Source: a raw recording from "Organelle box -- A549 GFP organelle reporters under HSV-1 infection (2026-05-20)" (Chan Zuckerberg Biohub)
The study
Live A549 human lung adenocarcinoma cells, each well carrying one GFP-tagged organelle marker, are filmed uninfected or after addition of mCherry-tagged herpes simplex virus 1 (HSV-1) at MOI 3. The collection allows organelles, cell shape and nuclei to be compared between the two conditions over time.

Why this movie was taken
It is one of 15 infected fields with this marker (well B3); 9 uninfected fields come from well A3. It was not chosen for what it shows and may be uneventful. Four panels show one field. Top left: GFP-tagged LAMP1, a lysosome marker, as a maximum projection that may not span the cells' whole depth. Top right: label-free phase, one plane, reconstructed from brightfield. Bottom left: the virus's mCherry, which fills infected cells, one plane. Bottom right: Hoechst (DNA), one plane. Spinning-disk confocal; 0.349 µm per pixel. Only 8 frames, at 0, 3, 6, 9, 12, 15, 18 and 21 h after virus addition, so cells can move, divide or detach unseen between frames. Contrast is fixed, with gamma 0.7 for fluorescence; the brightest parts can saturate. Bleaching, drift and focus are uncorrected. Fields of one well may overlap and are not independent replicates.

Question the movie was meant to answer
Do LAMP1-GFP distribution, cell shape, viral mCherry signal and Hoechst-stained nuclei change over 21 h after virus addition, and if so when and in which cells?

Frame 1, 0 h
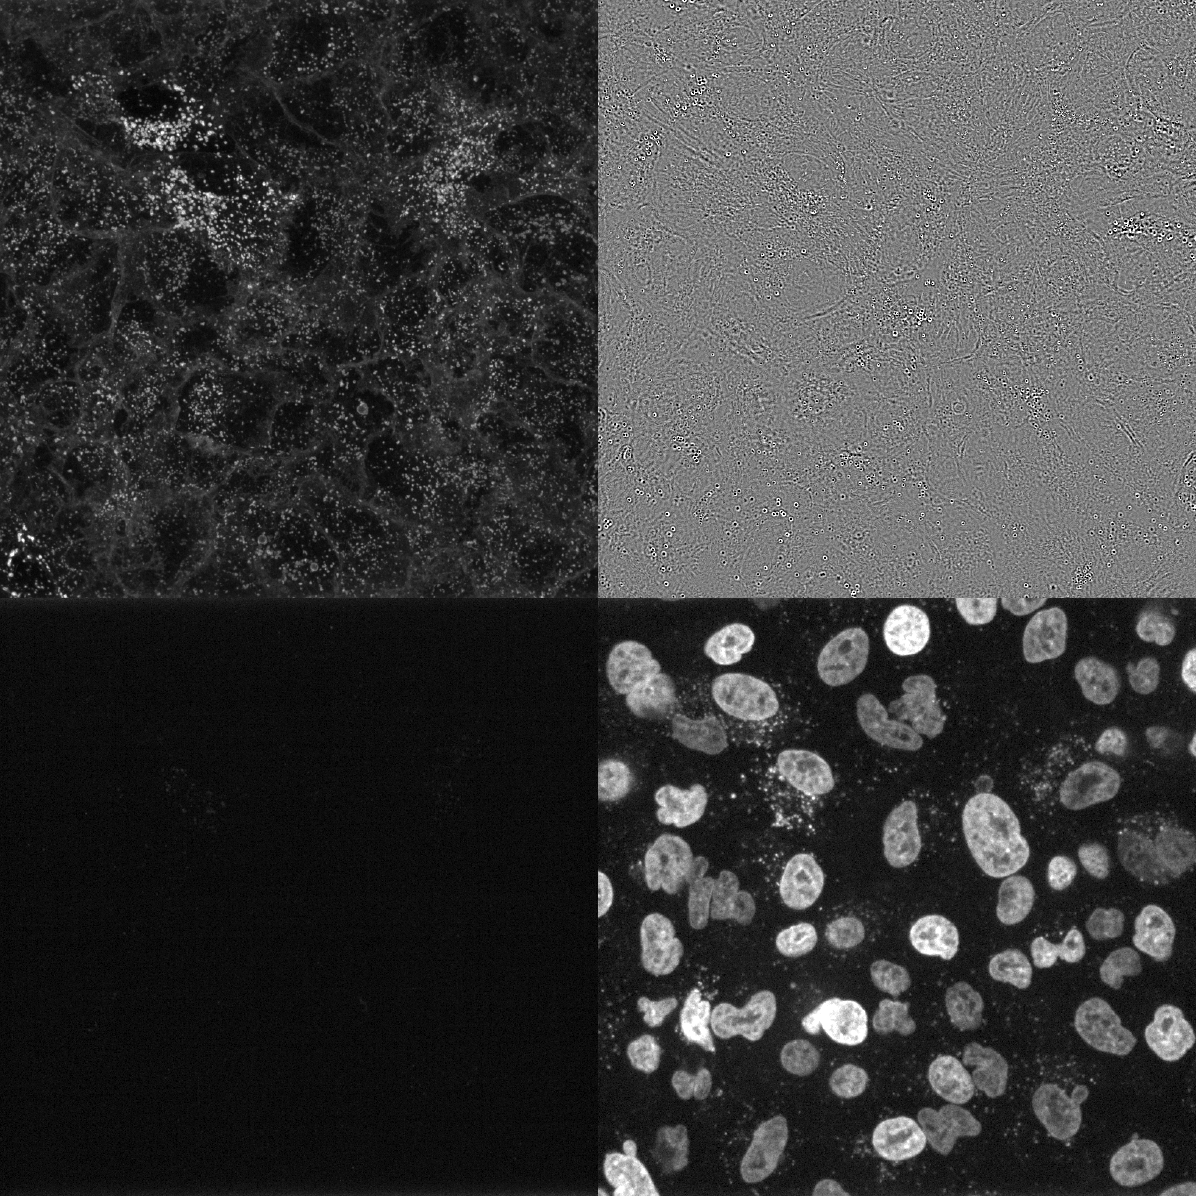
These A549 lung adenocarcinoma cells form a confluent, flat epithelial sheet, and their lysosomes carry LAMP1-GFP. LAMP1 is a heavily glycosylated protein of the lysosomal membrane. Lysosomes normally move along microtubules between the cell periphery and the perinuclear region, degrading endocytosed and autophagic cargo. HSV-1 is known to enter cells, deliver its genome to the nucleus, replicate there in compartments that displace host chromatin, and reorganise the cytoskeleton and membrane traffic. The experiment asks whether lysosomes, cell shape and nuclei change as viral mCherry accumulates.

At virus addition the cells show no sign of viral gene expression: mCherry is essentially absent, as expected before newly made protein builds up. LAMP1 marks hundreds of separate puncta spread through the cytoplasm around unlabelled nuclei, with fainter signal along cell borders, probably the plasma-membrane pool. A few cells have much brighter, denser perinuclear clusters, so reporter level or lysosome load already varies before infection. Hoechst specks lie in the same regions, probably dye trapped in acidic lysosomes, though bleed-through is possible. The nuclei keep textured chromatin with dark nucleolar gaps. Many are lobed, unequal in size or carry small blebs, so irregular nuclei are this population's baseline, probably reflecting cancer-cell aneuploidy, and cannot later be credited to the virus alone.

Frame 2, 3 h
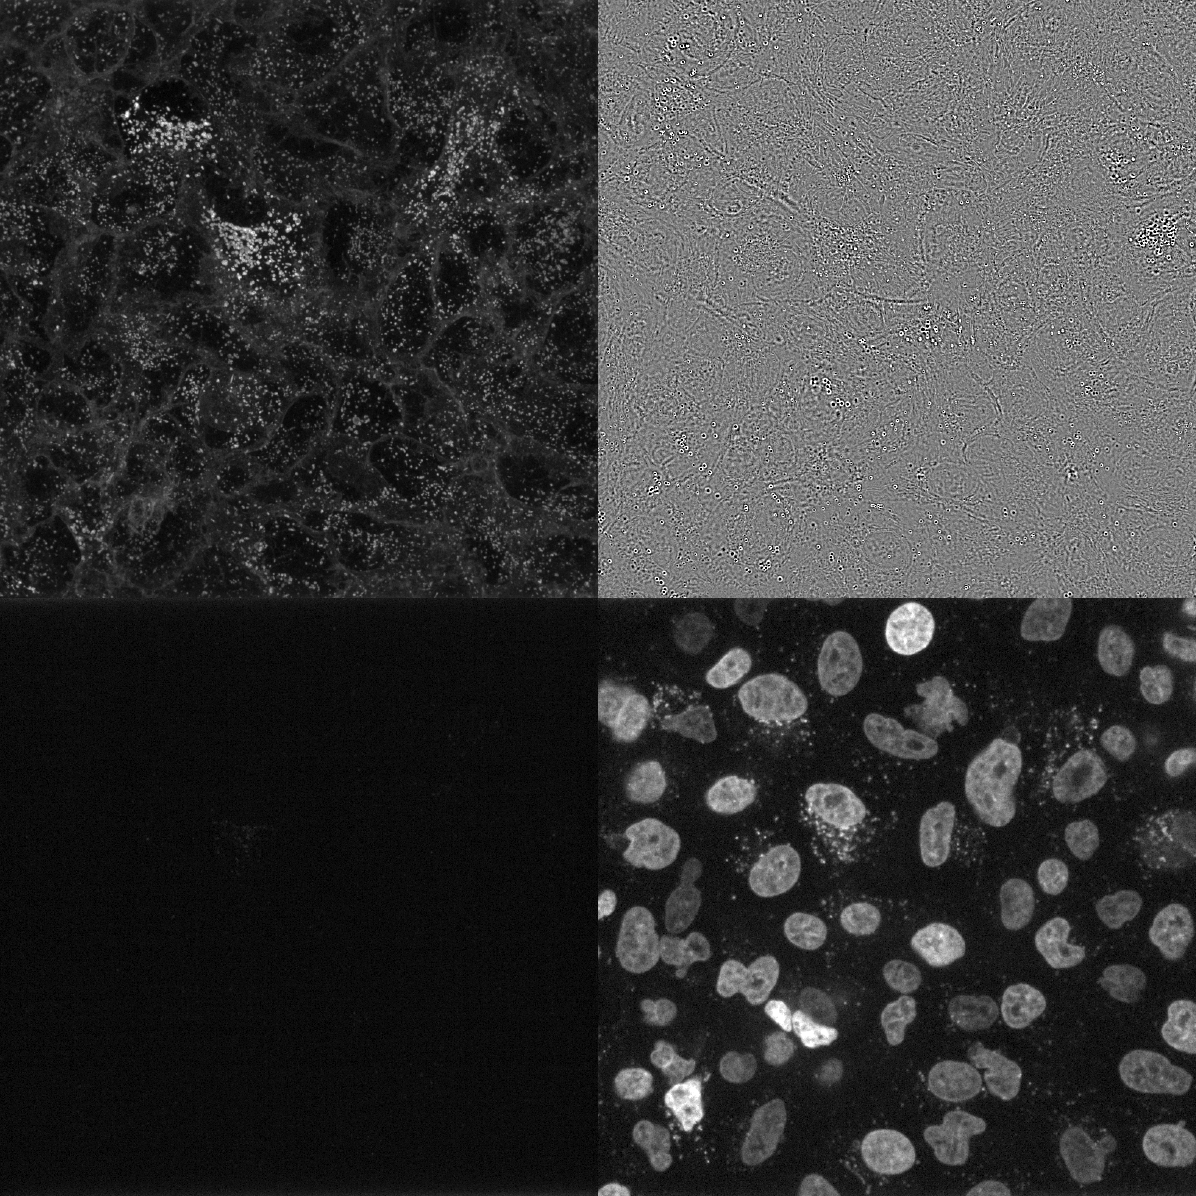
Viral gene expression is still undetectable at 3 h. HSV-1 can enter cells and begin immediate-early transcription within this time, so infection may be under way before enough mCherry has been made and matured to see. The few faint mCherry specks lie over the LAMP1-rich cell and have shifted with its lysosomes since 0 h, when they were already present, so they are probably autofluorescence or bleed-through rather than viral protein.

The sheet stays confluent while its cells rearrange. In the more central of the two most LAMP1-rich cells, the lysosomes draw into a tighter cluster on one side of the nucleus, probably through dynein-driven transport toward the microtubule-organising centre. The other was already clustered on one side at 0 h and has not tightened measurably. Most other cells keep scattered puncta, so this is not a population-wide response.

Most nuclei retain textured chromatin and nucleolar gaps, without clear viral displacement of chromatin. One very bright nucleus with a side lobe is probably now the compact, angular pair of Hoechst bodies nearby. That would suggest condensation or fragmentation, but the 3 h gap leaves its identity and cause uncertain.

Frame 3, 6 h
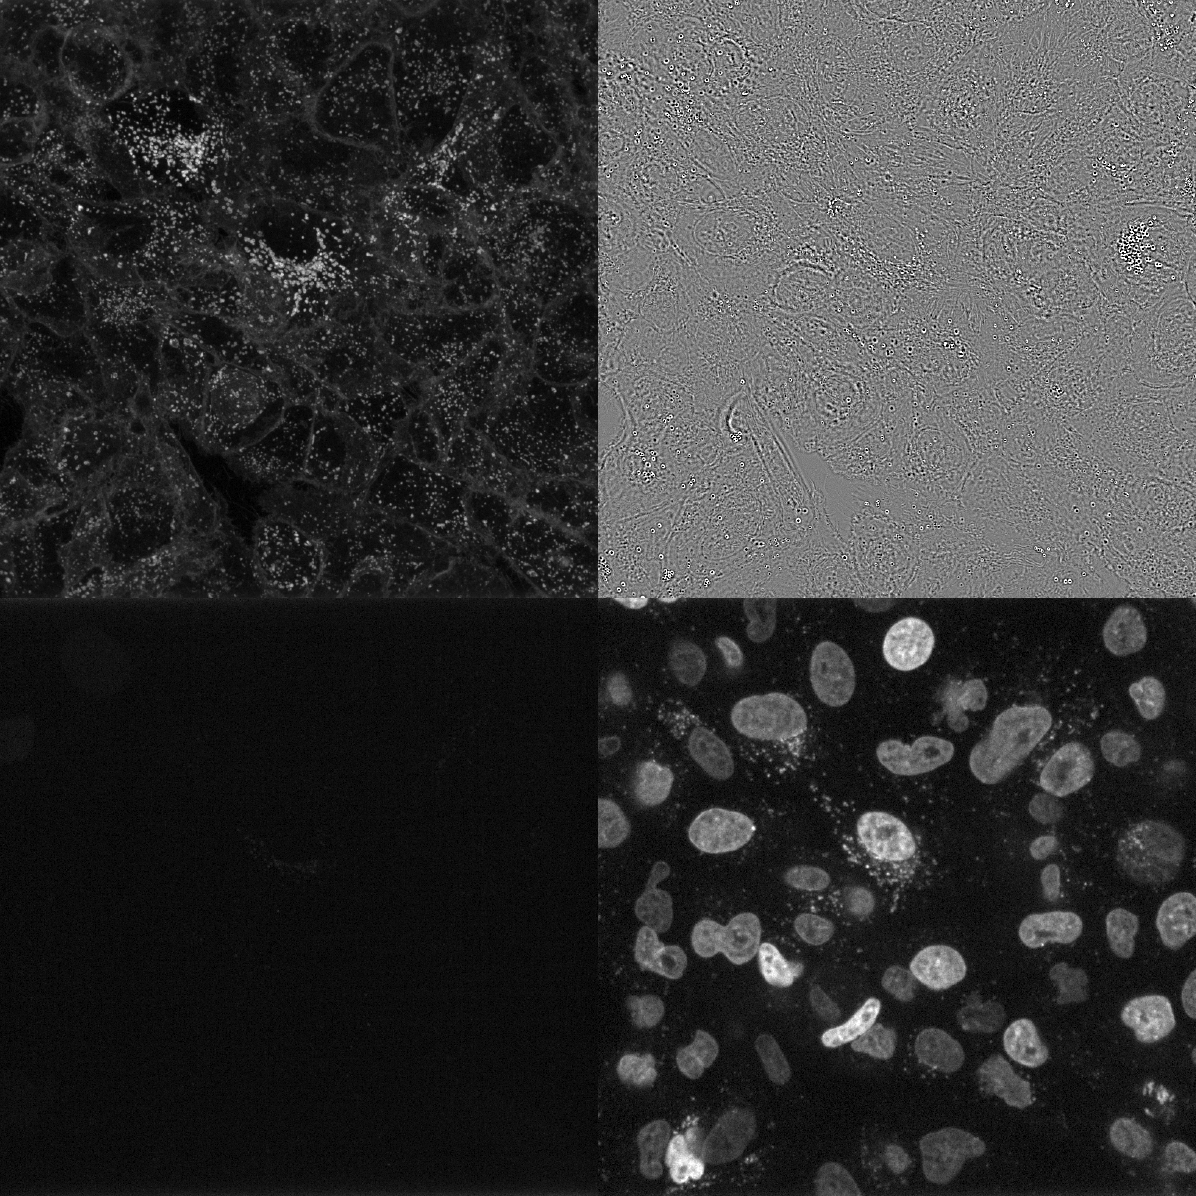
Viral gene expression probably becomes detectable now. Two neighbouring cells near one corner of the field carry a very faint, diffuse, cell-sized mCherry haze over dim nuclei, unlike the specks that still track the LAMP1-rich cell's lysosomes. LAMP1 outlines both cells with rounded borders, which may reflect early rounding. The haze is weak but stands above nearby background.

The sheet has begun to lose confluence: a wedge-shaped gap has opened among elongated cells with straight, taut edges, and a smaller one at the field's margin. Retraction under actomyosin tension, migration or an unseen detachment could explain them. The wedge's cells show no mCherry, so infection cannot be assigned as the cause.

Lysosomes remain clustered beside the nucleus in the two LAMP1-rich cells and scattered in most others, so there is still no population-wide shift. Most nuclei keep textured chromatin. One mCherry-negative cell instead shows separate, condensed Hoechst clumps, probably mitotic chromosomes, so some cells may still be dividing; fragmentation is the alternative. The bright Hoechst pair suspected of fragmenting at 3 h is probably now two separated nuclei, one elongated with visible internal texture, which argues against that reading and fits recent daughters or motile neighbours.

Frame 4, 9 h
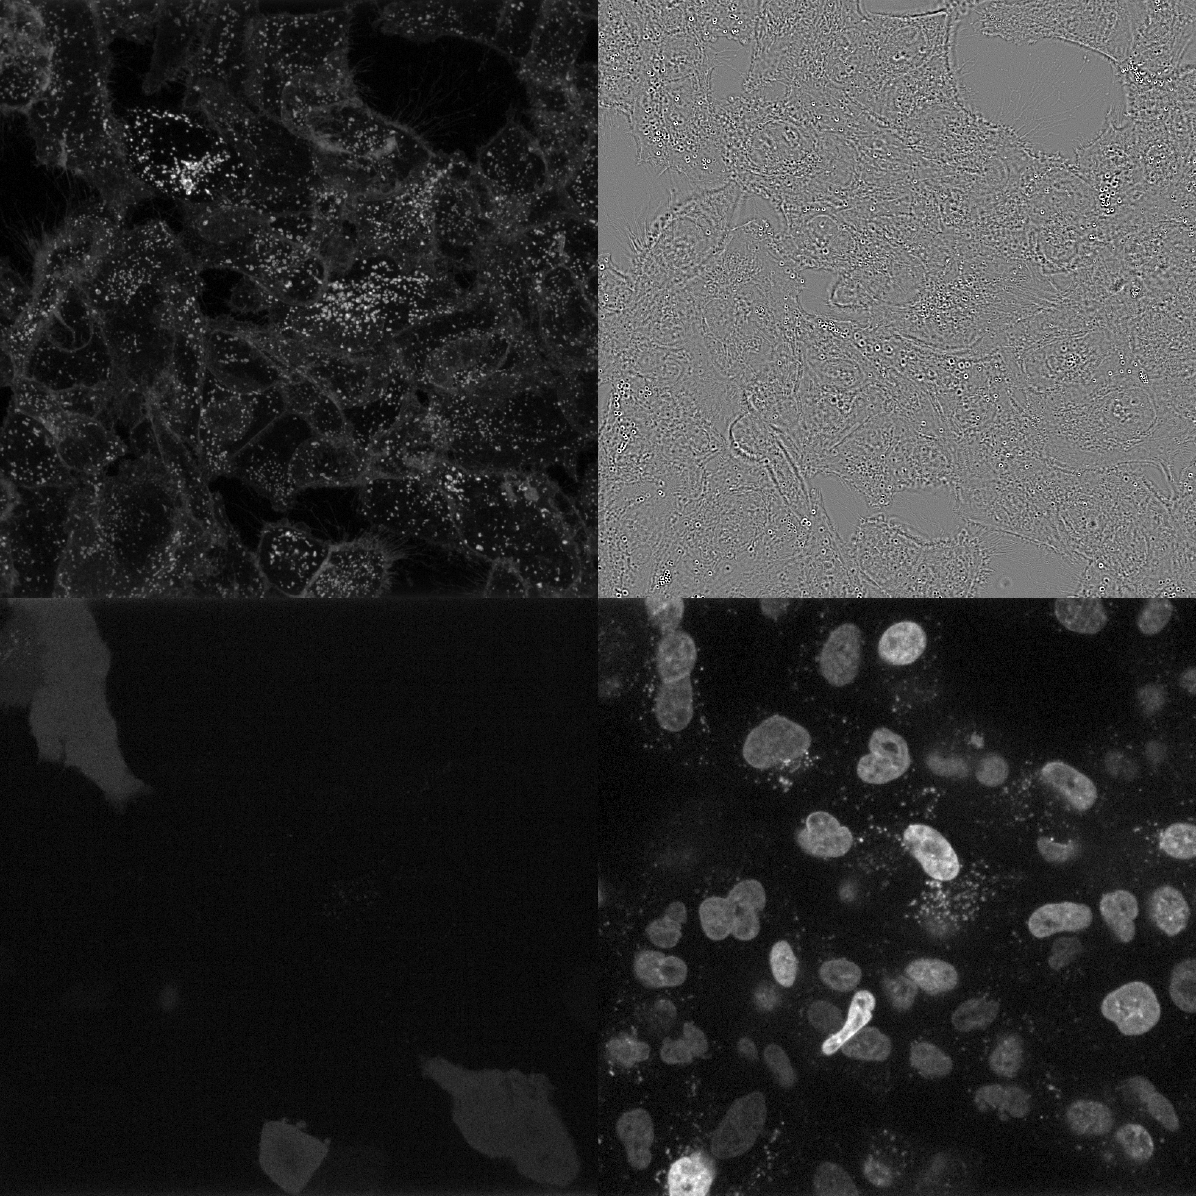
Viral gene expression is now clear in a minority of cells. mCherry diffusely fills an elongated cell in the corner suspected at 6 h, probably one of the two noted then. It also fills two cells on the opposite side of the field; a fainter neighbour remains in the corner, and about four other cells carry a barely detectable haze. Most cells are still negative, perhaps because they took up fewer genomes, silenced them or started later. Onset is known to differ by more than 3 h between cells in a single HSV-1 infection [PMC5671993].

The clear expressers remain attached and angular, so viral protein accumulates before full rounding. The corner cell contains a chain of at least two abutting nuclei, with a third at the field's edge; fusion or pre-existing multinucleation could explain them. Their chromatin shows no clear viral displacement.

The sheet has opened several further gaps, some spanned by thin LAMP1-bearing threads, probably retraction fibres. The largest is bordered by mCherry-negative cells, so retraction does not simply follow visible viral expression.

One LAMP1-rich cell, still mCherry-negative, has loosened its lysosome cluster into a broader band, while the other keeps its cluster tight. Lysosome clustering can therefore loosen again and is not evidently virus-linked here.

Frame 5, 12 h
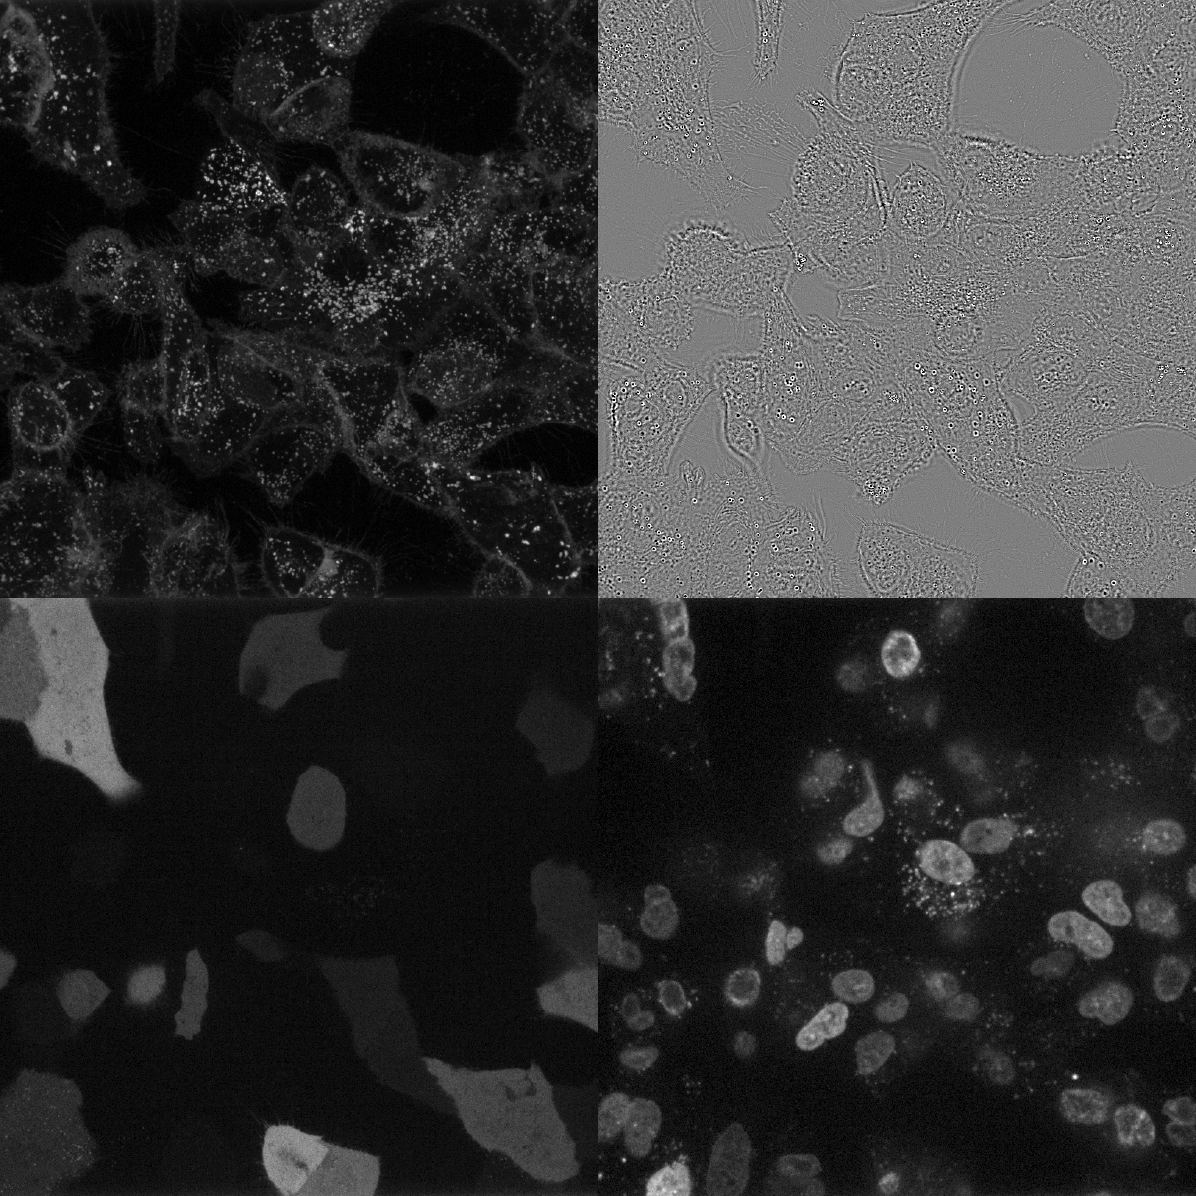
Viral gene expression has spread from a few cells to more than a dozen, and early expressers such as the corner cell are now much brighter. The wide range of intensities fits unequal genome dose and staggered onset within the first infection; some late starters could reflect secondary spread.

The nuclei now show the first convincing chromatin change. In several mCherry-positive cells, Hoechst forms a rim around a dark interior, and in the corner cell it has become patchy. In one upper cell, a nucleus that was evenly textured at 9 h has begun to hollow. HSV-1 replication compartments are known to push host chromatin outward [PMC5378911], so this is their probable cause. Most mCherry-negative nuclei keep their texture.

The sheet retracts further, leaving wide gaps over about a fifth of the field. Some expressing cells are compact and rounded; others remain spread and angular. Both LAMP1-rich cells remain mCherry-negative, yet one has regathered its lysosomes, so clustering still does not track viral expression. A few expressers, including the corner cell, carry coarser LAMP1 bodies, possibly enlarged or fused lysosomes. One newly positive lower cell also contains bright mCherry specks, possibly viral aggregates, which do not coincide with its LAMP1 bodies.

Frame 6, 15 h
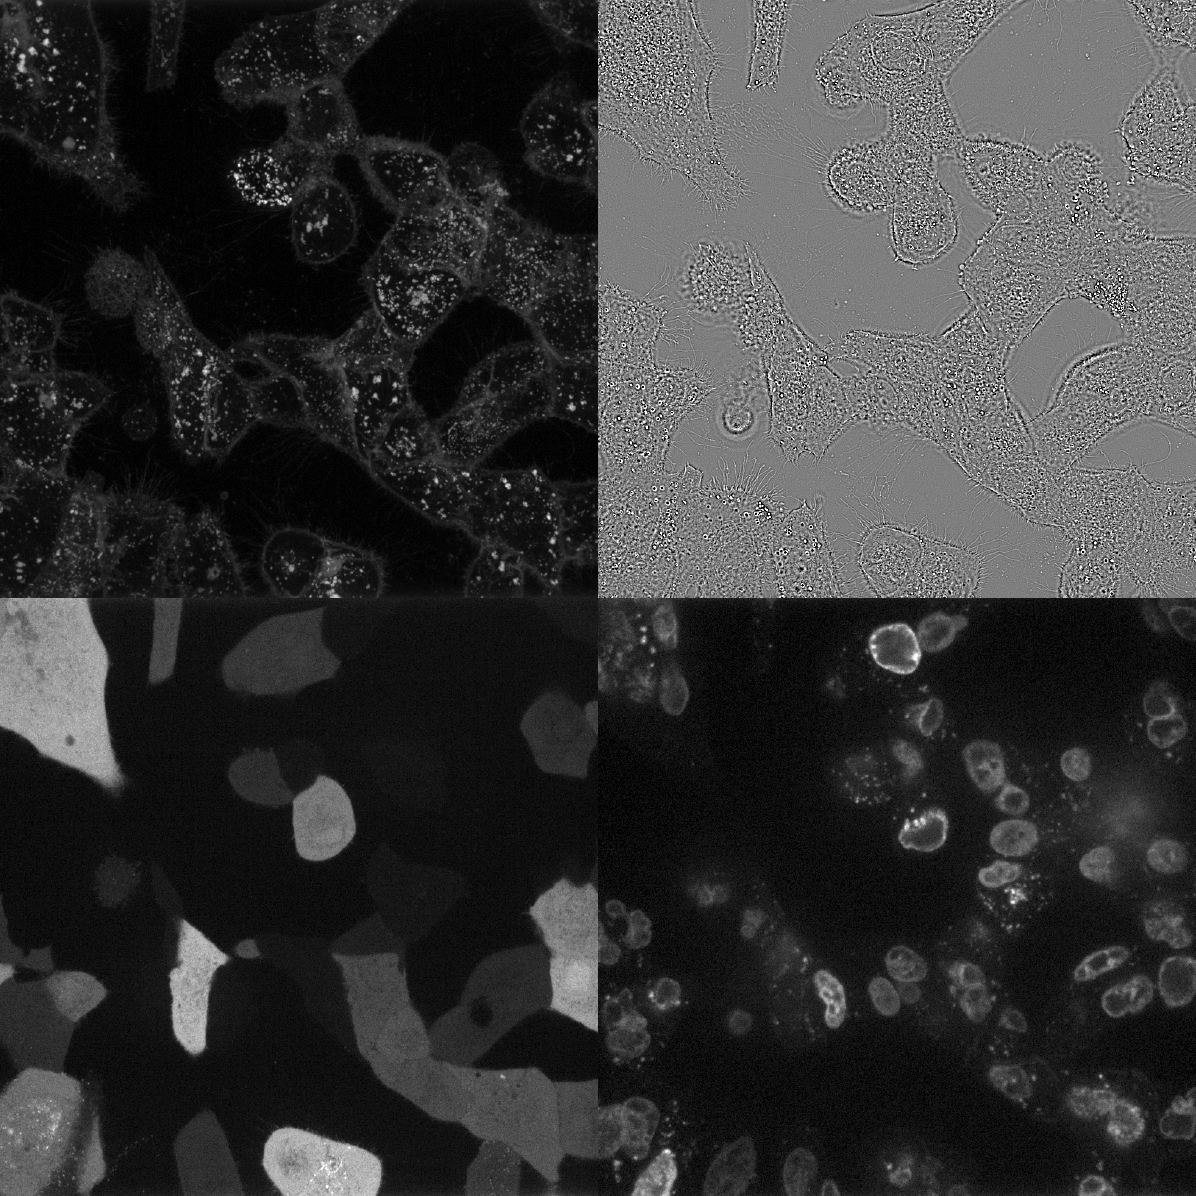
Viral gene expression has now reached most of the remaining cells, and chromatin displacement has spread with it. Many nuclei have Hoechst rims around dark interiors. The compact central cell brightens in mCherry as its nucleus becomes a clumped shell, consistent with expanding replication compartments.

The corner pair may have fused: the sharp mCherry step seen at 12 h has vanished into one even level and the LAMP1 border between the two cells is gone, as membrane merger and cytoplasmic mixing would produce. The lower-edge pair and a cord pair have also evened out, but LAMP1 still outlines the two lower-edge cells, so there the dimmer cell has more probably caught up.

The sheet contracts into cords and clusters around a wide central gap. One rounded expresser, its nucleus already a Hoechst rim at 12 h, has left no LAMP1, mCherry or Hoechst in its place, so it has detached, moved or lifted out of view. The small mCherry-negative body beside its place is probably the neighbour already there at 12 h, now rounded, with its nucleus still whole. Both LAMP1-rich cells have probably become weakly mCherry-positive and compact, so their crowded lysosomes may partly reflect rounding. Coarser, sparser LAMP1 bodies now occur in many expressers and also in cells with little mCherry, suggesting lysosome swelling, fusion or clustering. Bright mCherry specks are more numerous in the lower cells but do not preferentially overlap LAMP1, so viral aggregates are likelier than lysosomal uptake.

